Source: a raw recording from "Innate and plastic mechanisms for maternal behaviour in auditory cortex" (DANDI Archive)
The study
The authors image neurons in the auditory cortex of female mice during tones, recorded pup distress calls and calls morphed in tempo, to ask how much of the cortex's sensitivity to pup calls is innate and how experience with pups and oxytocin shape it. Virgin females can learn to retrieve pups while co-housed with a mother and litter.

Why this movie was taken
It is one of many recordings used to measure responses to calls with different intervals between syllables. This virgin (C57BL/6) was imaged 24 h after her first retrieval. Earlier, during co-housing, slowed calls were played while her oxytocin neurons were inhibited with halorhodopsin. Morphed calls were played during imaging; sound times are not stored, and the session label names call 71b, a prototypical call. One grey panel shows in vivo two-photon imaging of synapsin-driven GCaMP6f in neurons (brighter as calcium rises with firing). The excerpt is raw frames 429-662 of 820, 0-59.14 s, about 0.256 s per frame. A running mean of 3 frames (0.8 s) blurs fast events; light spatial smoothing, fixed contrast, gamma 0.7. No motion or bleaching correction; scale not recorded; orientation may be rotated or mirrored. No structures are labelled.

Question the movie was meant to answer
Which cells, if any, change brightness during the recording, when, and how does activity vary across the field?

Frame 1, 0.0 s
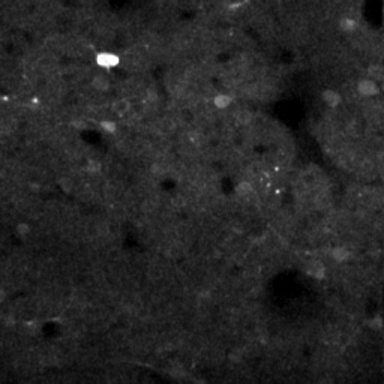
This is a living patch of auditory cortex, where excitatory neurons and interneurons lie in a dense neuropil of axons and dendrites fed by blood vessels. When sound-driven input makes a neuron spike, calcium enters through voltage-gated channels and GCaMP6f brightens, then fades over several hundred milliseconds as calcium is cleared. The experiment asks which cells in this newly retrieving virgin respond to pup calls of different tempo. In other work, oxytocin is thought to help such tuning by weakening inhibition.

At this moment most of the network looks quiet: the neuropil glows dimly and evenly, and only a scattering of somata stands out. One neuron, with short processes leaving its soma, saturates the display; it could be firing strongly or simply be rich in indicator, and one frame cannot separate these. A faint ring-shaped cell shows GCaMP kept out of the nucleus, as in healthy neurons, whereas several moderately bright cells look filled, perhaps from heavier expression. Beads strung along a thin process are probably varicosities of a neurite, while a tight cluster of puncta could be neurites or autofluorescent granules. The branching dark channel and large dark patch are probably vessels, whose blood carries no indicator. Only changes from this baseline will reveal activity.

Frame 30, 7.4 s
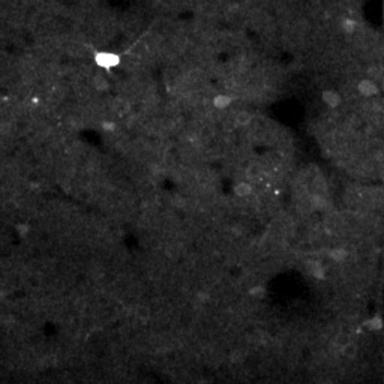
The network is firing sparsely, with individual neurons active one after another while the neuropil stays almost flat. A dim neuron below the small dark patch brightens along with one process, peaks near 1.3 s and fades over the next few seconds. A different neuron near the punctate cluster then lights up through several branching dendrites. Its dendrites begin to brighten from about 1.5 s, while its soma is still near baseline, and both jump together by 2.6 s; the arbor then fades first and the soma lingers. Spikes back-propagating and opening voltage-gated channels probably drive the jump. The earlier dendritic rise could be synaptic input, a local dendritic event, or a few spikes raising calcium sooner in thin branches than in the bulky soma.

The saturated neuron dims slightly for 5 s, then between 5.4 and 5.9 s its soma steps up past the display limit and its dendrites brighten. The dendrites start to dim by 7.4 s, but the soma stays at the limit. This partly resolves the earlier ambiguity: it sits at a high baseline, yet can still raise its calcium. A soma beside the large dark patch more than doubles, peaks near 6.4 s and fades, and one near the field's edge starts to rise at 7.4 s. The vessels hold still, so firing explains both better than focal drift. Without sound times, calls cannot be separated from spontaneous firing.

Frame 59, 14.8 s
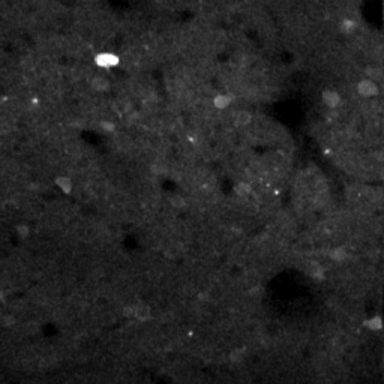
The field-edge soma peaks near 9.2 s and slowly declines, and the saturated neuron's dendrites dim while its soma stays at the display limit; then the network produces a brief, scattered burst of activity. From 11.5 s, peaking near 12.3 s, calcium rises along a long thin neurite with side branches, in a separate short neurite and in puncta elsewhere, including beside the branching vessel. The long neurite points toward the saturated neuron, but no join is visible, so its parent cell is uncertain. Such near-coincidence could reflect shared input, perhaps a call, or chance.

The neurite is back near baseline by 13.3 s, yet a bead on it falls only to about a third of its peak and lingers through 14.8 s, with a slight second rise near 14.5 s; probably this is a bouton or dendritic swelling with slower calcium clearance and some repeated activity. A punctum in the tight cluster also flares at 12.3 s and fades, so at least that one is probably a neurite rather than an autofluorescent granule.

Somata join later: a ring-shaped neuron in the lower field peaks near 13.6 s and dims, and a triangular neuron near the left edge peaks near 14.1 s and has partly dimmed by 14.8 s. The neuropil stays almost flat, so activity remains sparse.

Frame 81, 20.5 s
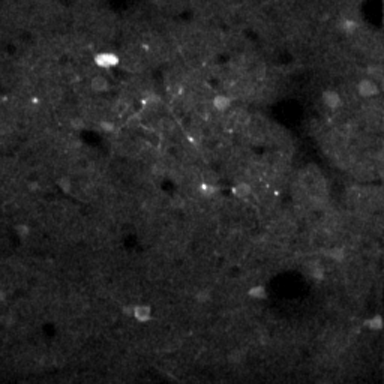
The network passes activity among individual cells rather than firing together. The triangular neuron fires again, rising from 15.1 s to a second, larger peak near 15.9 s, and then fades. The ring-shaped neuron in the lower field jumps between 15.9 and 16.6 s, brightening in its cytoplasm and the processes on both sides. It stays bright through 18.7 s and then declines. GCaMP6f decays within several hundred milliseconds, so this plateau probably reflects repeated spiking, not one brief burst. A soma beside the large dark patch follows, peaking near 19.5 s.

Two puncta flanking a small dark gap in mid-field rise from 18.7 s and remain bright. By 20.5 s several upper-field neurites join, including the long one through the bead seen earlier, which had dimmed and now recovers. A second neurite, with its own bright bead beside a pale soma, had already appeared faintly at 17.7 s, so these processes fire repeatedly. Shared input could explain the clustering, possibly a call, but spontaneous activity fits equally well. Most somata and the broader neuropil stay near baseline.

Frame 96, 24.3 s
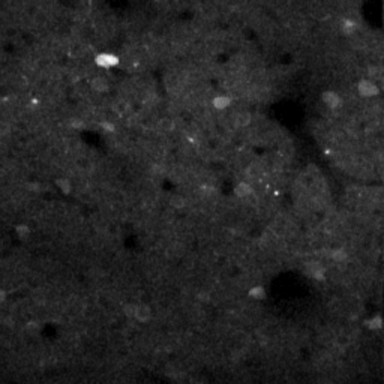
The upper-field neurites reach a shared calcium peak and then fall quiet, while activity turns up elsewhere. At 21.0 s the long neurite lights up along its shaft and side branches, together with a neighbouring branched process and a thin process below the saturated neuron. Such synchrony suggests branches of one arbor or common input, but the joins cannot be traced with confidence.

The shaft loses half its signal in about 0.7 s and is at baseline by 22.5 s, while the bead takes about twice as long and is still faintly visible at 24.3 s. This repeats its earlier behaviour, favouring slow calcium clearance in a swelling with little membrane for its volume, though local firing remains possible. The puncta flanking the dark gap also fade, and the ring-shaped neuron returns to near baseline.

The soma beside the large dark patch fires a second time, doubling between 22.3 and 23.3 s before it declines. A punctum beside the saturated neuron flares from 21.5 to 23.0 s, the triangular neuron brightens modestly again near 22 s, and thin neurites appear briefly in the lower field around 22.5 s. The saturated soma, at the display limit until about 15 s, keeps sinking slowly while its neighbours hold steady, so its calcium is probably still falling many seconds after its dendrites went quiet. By 24.3 s a lone punctum beside the branching vessel lights up. The broad neuropil stays nearly flat, so activity remains sparse.

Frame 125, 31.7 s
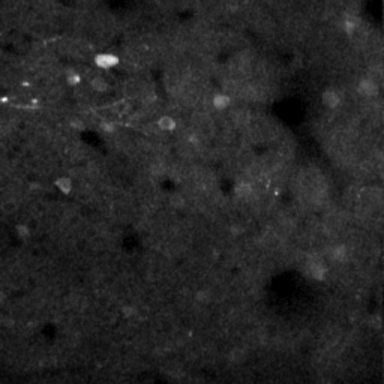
Different sets of cells and processes take turns in the upper field, ending in a burst that recruits somata as well as neurites. At 24.6-25.3 s the pale soma with its own beaded process fires again, along with a short neurite below it and a curved neurite beside the branching vessel, while the long neurite stays dark. The patch-side soma and these signals fade by about 26.9 s. The curved neurite returns near 27.6 s, a short neurite at the upper edge peaks near 28.5 s, and a punctum at the left rises from 28.7 s to a peak near 29.7 s.

From 30.2 s the triangular neuron and a ring-shaped upper-field neuron brighten in their cytoplasm, leaving dark nuclei. The ring-shaped neuron peaks near 31.0 s and the triangular one near 31.2 s, when a compact soma near the saturated neuron also jumps. Several thin neurites and a left-edge punctum join by 31.7 s, as the triangular neuron starts to dim.

The staggered recruitment suggests common input arriving over seconds or local recurrent drive. Bursts near 12, 21, 25 and 31 s use only partly overlapping members; they could reflect repeated calls, but without sound times this cannot be shown. Right-side somata look softer at 31.7 s, so slight focal shift may contribute there; the abrupt neurite signals are better explained by calcium.

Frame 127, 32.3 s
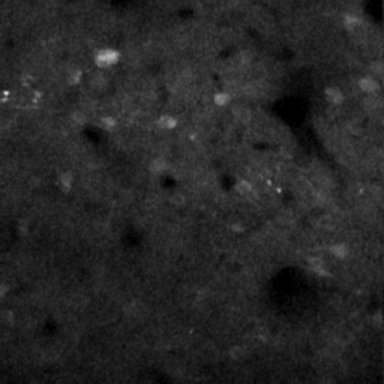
The cortex itself is moving under the objective here, so most of the brightness change cannot be read as firing. Neurons and unlabelled vessels shift together in the same direction, by about a fifth of a cell body's width at 32.3 s, and the left-edge puncta appear double because the running mean blends their old and new positions. A movement of the animal or a pulse of brain motion could do this.

The saturated neuron, the compact soma beside it and the triangular neuron all dim and blur, while the upper-field neurites nearly vanish by 32.3 s. GCaMP6f decay after the burst could contribute, but smearing and a change of focal plane would dim all of them together too. Meanwhile, somata near the branching vessel and a soma beside a mid-field dark gap become somewhat clearer, as expected if a slightly different depth enters focus.

The burst itself stands, because it came before the shift: the triangular neuron had peaked by 31.2 s, and the compact and ring-shaped cells had already risen, while the tissue was still. Only the ring-shaped neuron's second rise, at 31.7-32.0 s, coincides with the movement and stays uncertain.

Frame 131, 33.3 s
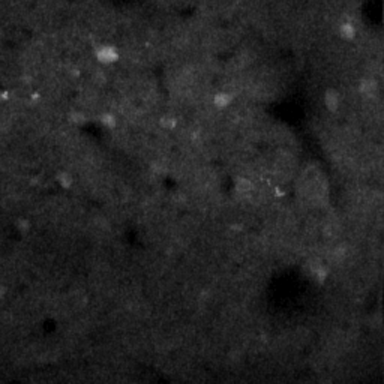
The cortex has still not returned to its earlier position, and the imaging plane now appears to cut through a somewhat different depth. The unlabelled vessels show this best, since calcium cannot change them: a narrow dark channel opens between the upper-field somata from about 33.0 s, while a small dark gap near the branching vessel fades. The left-edge puncta become single again, so sideways movement has probably slowed, but the depth shift persists.

The neurons change in the same mixed way. A mid-upper soma dims by 32.8 s and stays dim, and the punctum beside it nearly disappears, whereas the soma near the upper-right vessel becomes compact and clearer by 33.3 s. A large pale oval also emerges beside the branching vessel; it is wider than neighbouring somata, so it may be neuropil rather than one cell. GCaMP6f decay could add to the dimming, but no change here can be securely assigned to firing.

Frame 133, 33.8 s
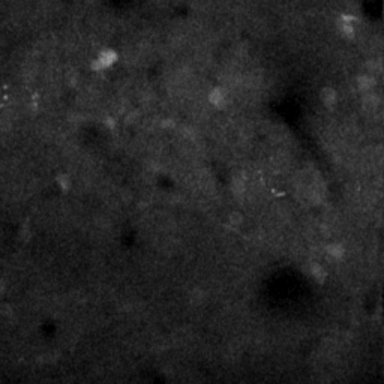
The cortex moves again, so the earlier slowing was only a pause, and calcium still cannot be read safely from brightness. At 33.5 s the formerly saturated neuron appears as two stacked copies, which merge into one slanted shape by 33.8 s. The left-edge puncta and the soma near the upper-right vessel also look split, as expected when the running mean combines different tissue positions; no cell has divided or sprouted. A movement of the mouse is a likely cause, though none is recorded here.

Depth probably changes too. The narrow dark channel between the upper-field somata fades, and mid-upper somata dim and spread, while a soma beside the large dark patch becomes clearer and a small ring-shaped cell emerges below mid-field by 33.8 s. Its dark centre suggests the plane now crosses a nucleus that excludes GCaMP. Firing could contribute to these gains, but simultaneous vessel changes favour movement.

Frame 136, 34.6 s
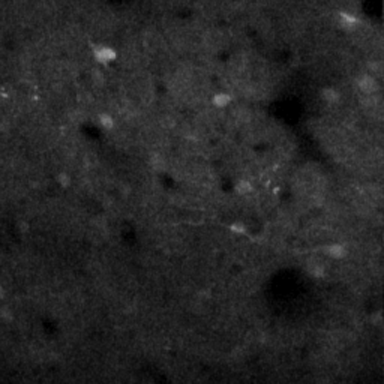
The cortex is probably slowing and settling, so one imaging plane is resolved again. Unlabelled gaps, probably small vessels, show this independently of calcium: the one beside the mid-left soma sharpens by 34.3 s, and several others appear across the upper field by 34.6 s. The formerly saturated neuron resolves into one soma with a short process, while the mid-upper and mid-left somata become compact, so their recovery is mainly optical rather than a shared burst of firing.

The strongest candidate for firing lies below mid-field. A thin neurite strengthens from 34.1 s, and by 34.6 s a small bright soma or swelling stands out with processes extending to both sides. GCaMP along such an arbor fits spikes spreading into dendrites, but the processes could simply have entered focus. It may be the ring-shaped cell seen at 33.8 s, though the shift leaves that identity uncertain. A soma beside the large dark patch also shows a process, with the same ambiguity.

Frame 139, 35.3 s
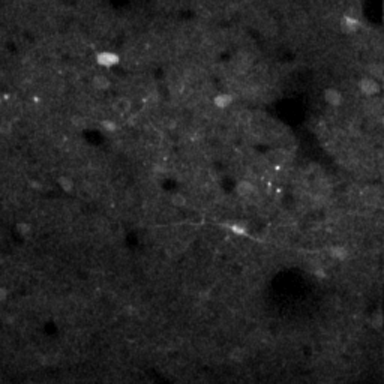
The cortex is probably settling close to its earlier plane, and one neuron below mid-field now gives the best evidence of firing since the movement began. Its small soma brightens step by step from 34.6 to 35.3 s, and the thin processes leaving both ends become continuous over a longer stretch. Spikes spreading into dendrites would raise GCaMP signal this way. Sharper focus must contribute, but the soma beside the mid-left vessel stays level meanwhile, so the field is not simply brightening as a whole. This cell lies far from the lower-field neuron active at 16-19 s and is a different one.

One punctum of the tight cluster, on the side toward the branching vessel, rises with it to about three times its usual level, whereas its neighbour only regains its former brightness. That punctum is therefore probably a neurite carrying a calcium signal, though a plane that cuts it better would look similar.

Most other gains look optical. The left-edge puncta resolve from smears into points, a ring-shaped neuron shows its dark nucleus by 35.3 s, and the formerly saturated neuron regains a crisp, bright outline. The beaded process of the pale upper-field soma also reappears at 35.3 s; renewed calcium or simple refocusing could explain it.

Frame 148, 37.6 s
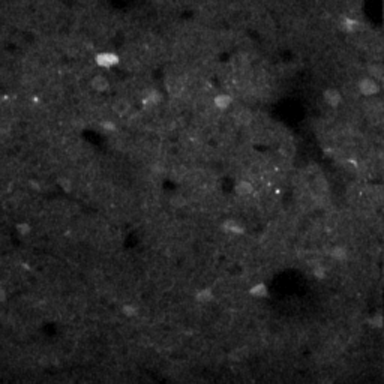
With the tissue steadier, firing can be read again, and activity passes from one set of processes to another. The neuron below mid-field peaks near 35.6 s and then lets its calcium fall. Its soma loses half its signal by about 36.6 s, and the process on the side of the large dark patch falls faster, to about a third of its peak by 36.4 s. Thin processes have more membrane for their volume, so they probably clear calcium faster. The surrounding tissue barely changes during this fall, which supports real firing at 35.3 s, though the soma's changing outline suggests some residual depth shift.

The pale upper-field soma and its beaded process fire next: the process, a short neurite below it and another toward the upper vessel brighten from 35.3 s, and the bead peaks near 36.4 s. This is the same set that was active near 25 s. The long neurite active at 12 and 21 s stays dark, so the two arbors can fire separately. Nearby vessels hold position, so the beaded process's return at 35.3 s was probably the start of renewed calcium rather than refocusing.

By 37.4 s, a soma bordering the large dark patch and a curved neurite beside the branching vessel light up. Other lower-field somata also become clearer, where slight focal drift may contribute.

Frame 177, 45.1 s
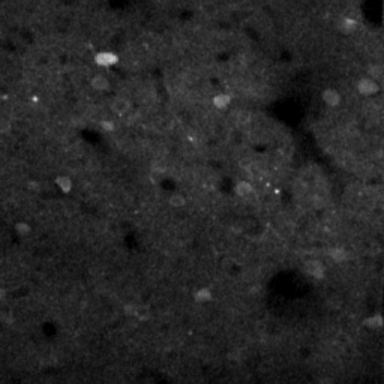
Single neurons and isolated processes take turns firing again, with no field-wide burst. The soma bordering the large dark patch peaks near 38.9 s, loses half its signal in about 1.3 s and is almost at background by 44 s, with a small bump near 42.7 s. That tail outlasts GCaMP6f's own decay, so its spiking probably tapered off. The neuron below mid-field completes its decline.

A punctum below the tight cluster flares by 40.2 s and fades over about 3 s, and another beside the branching vessel peaks near 42.2 s. With no shaft visible, each is probably a bouton or a neurite crossing the plane.

From 42.2 s a lower-field neuron brightens together with its branching processes, peaking near 42.8 s; the processes largely disappear by 43.8 s while the soma lingers. This is good evidence for spikes invading dendrites, with thin branches clearing calcium first. A mid-left neuron, probably the triangular one, follows at 43.8-44.3 s with a bright cytoplasmic rim, then dims. The long upper-field neurite and its bead return weakly near 44.8 s.

The pale upper-field soma fades after its bead does, over several seconds. It dimmed in the same way after firing near 25 s with the vessels still, so falling calcium explains this better than depth drift.

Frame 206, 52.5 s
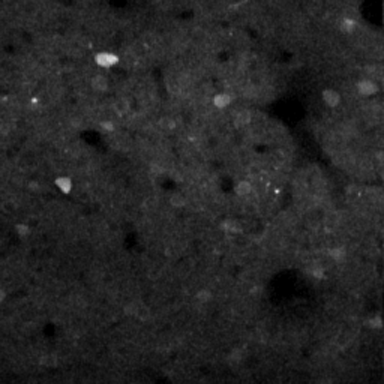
The triangular mid-left neuron delivers the clearest single-cell event of this interval. Its calcium falls almost to background by 47.6 s and stays low through 49.9 s, then jumps from 50.4 s to a peak near 51.5 s, about twice as high as its 44 s event, filling a bright cytoplasmic rim and the start of a process. Nearby vessels and the formerly saturated neuron hold steady then, so firing explains this far better than movement. By 52.5 s the soma has dimmed only partly and its process has faded; some continued spiking probably sustains it, with slower clearance in the soma contributing.

The formerly saturated neuron had its own smaller event first: it steps up by about a quarter between 45.1 and 45.8 s and relaxes over the next few seconds, so it still fires from its lower level.

From 49.2 s, peaking near 49.7 s, a branched neurite near the lower edge lights up strongly and is nearly gone by 51.2 s, while a short upper-edge neurite and a few puncta also brighten. The lower-edge process had already appeared briefly at 46.3 s, so it probably fires repeatedly. Common input could link these processes to the triangular neuron, but chance fits too.

Meanwhile the lower-field neuron sinks toward baseline, and a mid-field soma becomes faintly visible at 52.5 s. The neuropil stays flat.

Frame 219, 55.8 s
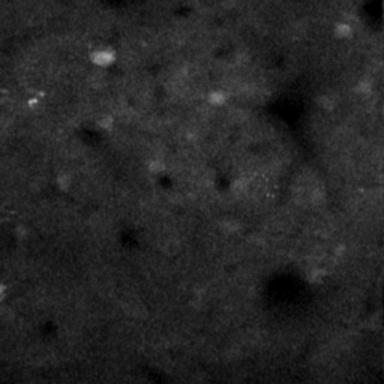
The network produces one more brief, sparse burst before the cortex moves again. The triangular neuron dims steadily from 52.5 to 54.8 s while nearby vessels hold still, so its spiking has probably tapered off and calcium is being cleared. The strongest new signal is at the left: the punctum there nearly doubles between 53.3 and 54.3 s, with a thin process running into it, so it is probably a swelling on an active neurite rather than a granule. By 54.3 s, two puncta on one side of the mid-field dark gap light up; they lie at different places from the pair that flanked the gap at 18.7 s. At the left edge, a thin process leading to a partly visible soma also brightens, clearest at 54.8 s. The near-coincidence could reflect shared input or chance.

By 55.8 s the vessels and somata have shifted together, the left punctum appears split, and the formerly saturated neuron is dim and blurred, so these late losses are not evidence of falling calcium. The pale oval beside the branching vessel is already clearer at 55.3 s, and a mid-field soma emerges by 55.8 s. The oval also appeared during the earlier movement, so the imaging plane has probably shifted to a similar depth, starting slightly before the obvious sideways displacement.

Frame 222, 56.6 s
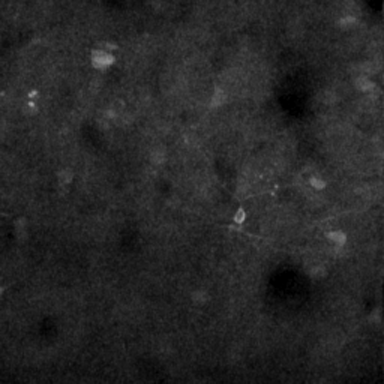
The cortex is still moving, and the imaging plane sweeps through different depths, so cells appear and vanish largely because they are crossed. By 56.1 s the unlabelled vessel forks clearly around the pale oval, then both the fork and the oval fade by 56.6 s. This supports the oval being neuropil enclosed by vessel branches rather than one cell. The formerly saturated neuron and left puncta look split again, as the running mean blends positions.

The striking newcomer is a small neuron below the tight cluster. Faint neurites appear near it at 56.3 s, and by 56.6 s its bright cytoplasm rings a dark nucleus, with thin processes running upward and to either side. Calcium from spiking may help reveal so much arbor, but two compact somata near the branching vessel emerge at once while the mid-upper soma fades, so refocusing is at least part of it. It may be the ring-shaped cell of 33.8 s, revealed then by a similar movement.

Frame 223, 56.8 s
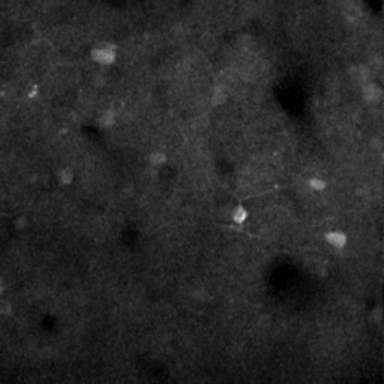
The cortex is still being carried away from its earlier plane, even though several structures look crisper at the new depth. The formerly saturated neuron shifts further between 56.6 and 56.8 s, by about a quarter of a cell body's width. Both compact somata near the branching vessel gain about half again in brightness together, as expected if the plane is moving toward them.

The small neuron below the tight cluster is now crossed through more of its soma. Its cell body looks wider and brighter by 56.8 s, with a second contour partly filling the dark nucleus, as expected if the running mean blends neighbouring depths. Its processes do not brighten with it: the forked upper one holds steady and the lower ones weaken slightly. Spikes invading the arbor should raise calcium there too, so the gain is probably mostly optical, although somatic calcium could still be rising.

Unlabelled vessel gaps on the left sharpen, and the split left puncta draw together. The doubled puncta of the tight cluster reduce to one beside the neuron's upper-right branch. Whether that punctum belongs to the branch or merely overlaps it cannot be told.

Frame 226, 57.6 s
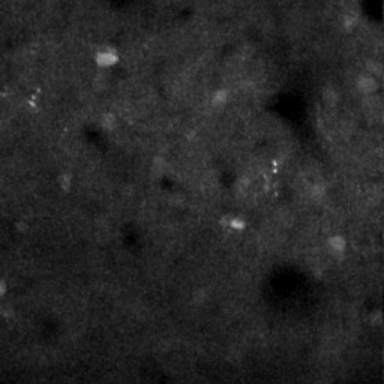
The cortex reaches the far end of this excursion at 57.1 s and then moves back, so the imaging plane leaves the depth that had exposed the small neuron below the tight cluster. Displacement of the formerly saturated neuron is greatest at 57.1 s, when both compact somata near the branching vessel are also brightest. The small neuron's soma gains a lower lobe at 57.1 s, splits into a ring with a cap at 57.3 s, and is a compact bright patch by 57.6 s. Ring and patch sit about half a soma apart, so this could be one tilted soma cut at successive depths and blended by the running mean, or two adjoining cells. Its processes vanish by 57.3 s, and loss of focus explains that better than calcium clearance, because the unlabelled branching vessel lengthens at the same time.

The tight cluster's puncta return as a column while both compact somata near that vessel fade and the mid-upper soma reappears, a partial return to the earlier depth. The punctum beside the upper-right branch disappears at 57.1 s while the branch is still faintly visible, suggesting mere overlap. The left puncta spread apart again, so no brightness change here securely reports firing.

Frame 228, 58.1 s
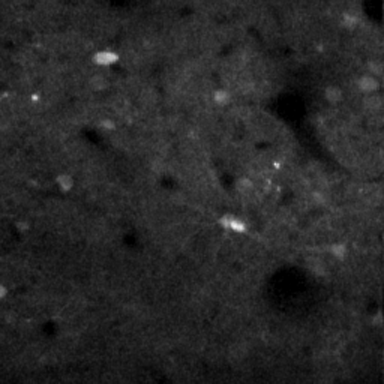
The cortex is probably settling again, and a single depth is coming back into focus. The left puncta merge into one by 58.1 s, and the unlabelled branching vessel and small vessel gaps regain crisp edges. The formerly saturated neuron tightens into a smooth oval at the same time, so much of its gain is optical.

The small neuron below the tight cluster brightens at each step, and faint processes fan out from its left end and lower right side by 58.1 s. Calcium from spikes spreading into its dendrites would fit, much like the two-sided arbor at 35.3 s, but that also followed movement, and refocusing alone could restore these branches. Its dimmer left lobe persists while the left puncta merge, which weakens my view that blended positions created the two-part soma; uneven cytoplasm or an adjoining cell is now more plausible.

The soma above the large dark patch dims and becomes triangular with a faint side process, probably because it is cut at another depth.

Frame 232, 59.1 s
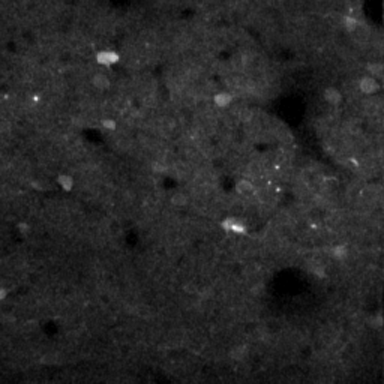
The cortex settles, and firing is becoming readable again as the excerpt ends. The tight cluster resolves into separate puncta, and the soma beside it regains a ring around its dark nucleus by 59.1 s, so those changes are mainly refocusing.

The small neuron below the cluster shows its branches most clearly at 58.4-58.6 s, then loses most of them by 59.1 s while its soma stays bright. Because its surroundings sharpen meanwhile, calcium clearing first from thin dendrites is plausible, as after 35.3 s, although the branches could also have left the plane. Its dimmer left lobe persists in focus, further favouring uneven cytoplasm or an adjoining cell over blended positions.

A short neurite beside the branching vessel, a curved neurite below it and a punctum above the large dark patch emerge from 58.6 s. The short neurite and the punctum keep brightening as the vessel holds nearly still, so they probably fire, with residual refocusing contributing. Activity remains sparse, and its link to calls remains untested here.

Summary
Neurons in this patch of auditory cortex fire sparsely and in turn. Spikes admit calcium, GCaMP6f brightens in the soma and sometimes the dendrites, and thin branches usually fade before the soma, while the neuropil stays nearly flat. One neuron lit its dendrites from 1.5 s and its soma at 2.6 s. The brightest neuron stepped up at 5.4-5.9 s, stayed at the display limit until about 15 s and then sank by about a third by 31 s, with a smaller step at 45.5 s. Upper-field processes fire in separate sets: a long beaded neurite at 12.3, 21.0 and weakly 44.8 s, and a pale soma with its own beaded process near 17.5, 20.5, 25 and 36.4 s; other neurites and somata joined at 30-31.7 s. A lower-field neuron held a plateau at 16.6-18.7 s, probably through repeated spiking, and another lower-field neuron fired with its branches at 42.8 s. The triangular mid-left neuron fired repeatedly, most strongly at 51.5 s. Brain movement at about 32-34.6 s and 55.6-58 s shifted vessels and cells together and changed depth, so brightness could not be read as firing. After each movement, a neuron below the tight cluster stood out, at 35.6 and 58-59 s. Oxytocin's role is not visible here.

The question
The movie answers this partly. It shows which cells change and when: the branching neuron (2.6 s), brightest neuron (5.5 and 45.5 s), field-edge soma (9.2 s), lower-field neurons (16.6-18.7 and 42.8 s), triangular neuron (14.1, 15.9, 22, 31.2, 44, 51.5 s), soma bordering the large dark patch (6.4, 19.5, 23.3, 38.9 s), and the neuron below the cluster (35.6 s, probably 58-59 s). Activity is scattered, with neurite signals recurring in the upper field, while many somata stay steady. Frames at 32-34.6 and 55.6-58 s cannot separate firing from movement; the burst peaking at 31.2 s came before the first shift. Without sound times, no event can be assigned to a call or tempo.

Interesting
1. The neuron below the tight cluster is barely visible at 0.0 s but bright at 35.6 and 59.1 s, although vessels look closely matched. In another recording of the same field it brightened after three of five movements, then faded over several seconds while the tissue was steady. It may fire with the animal's movement or arousal. I am fairly sure of its calcium rise and moderately sure of the link, which is not invariable. Recording locomotion and pupil size with motion-corrected volumes would test it.

2. A bead on the long upper-field neurite lost its signal about half as fast as its shaft after both 12.3 and 21.0 s. It may clear calcium slowly or receive local input. I am fairly sure of the difference, not the cause. Faster imaging with a structural label, and blocking glutamate receptors, would separate these.

3. The brightest neuron stepped up within half a second but took over 20 s to decline, while neighbouring somata held steady. So part of its brightness is probably sustained calcium rather than only rich indicator. It could be a tonically active interneuron or a cell that handles calcium poorly. I am unsure which. A red reference protein, cell-type labelling and targeted electrical recording would distinguish these.

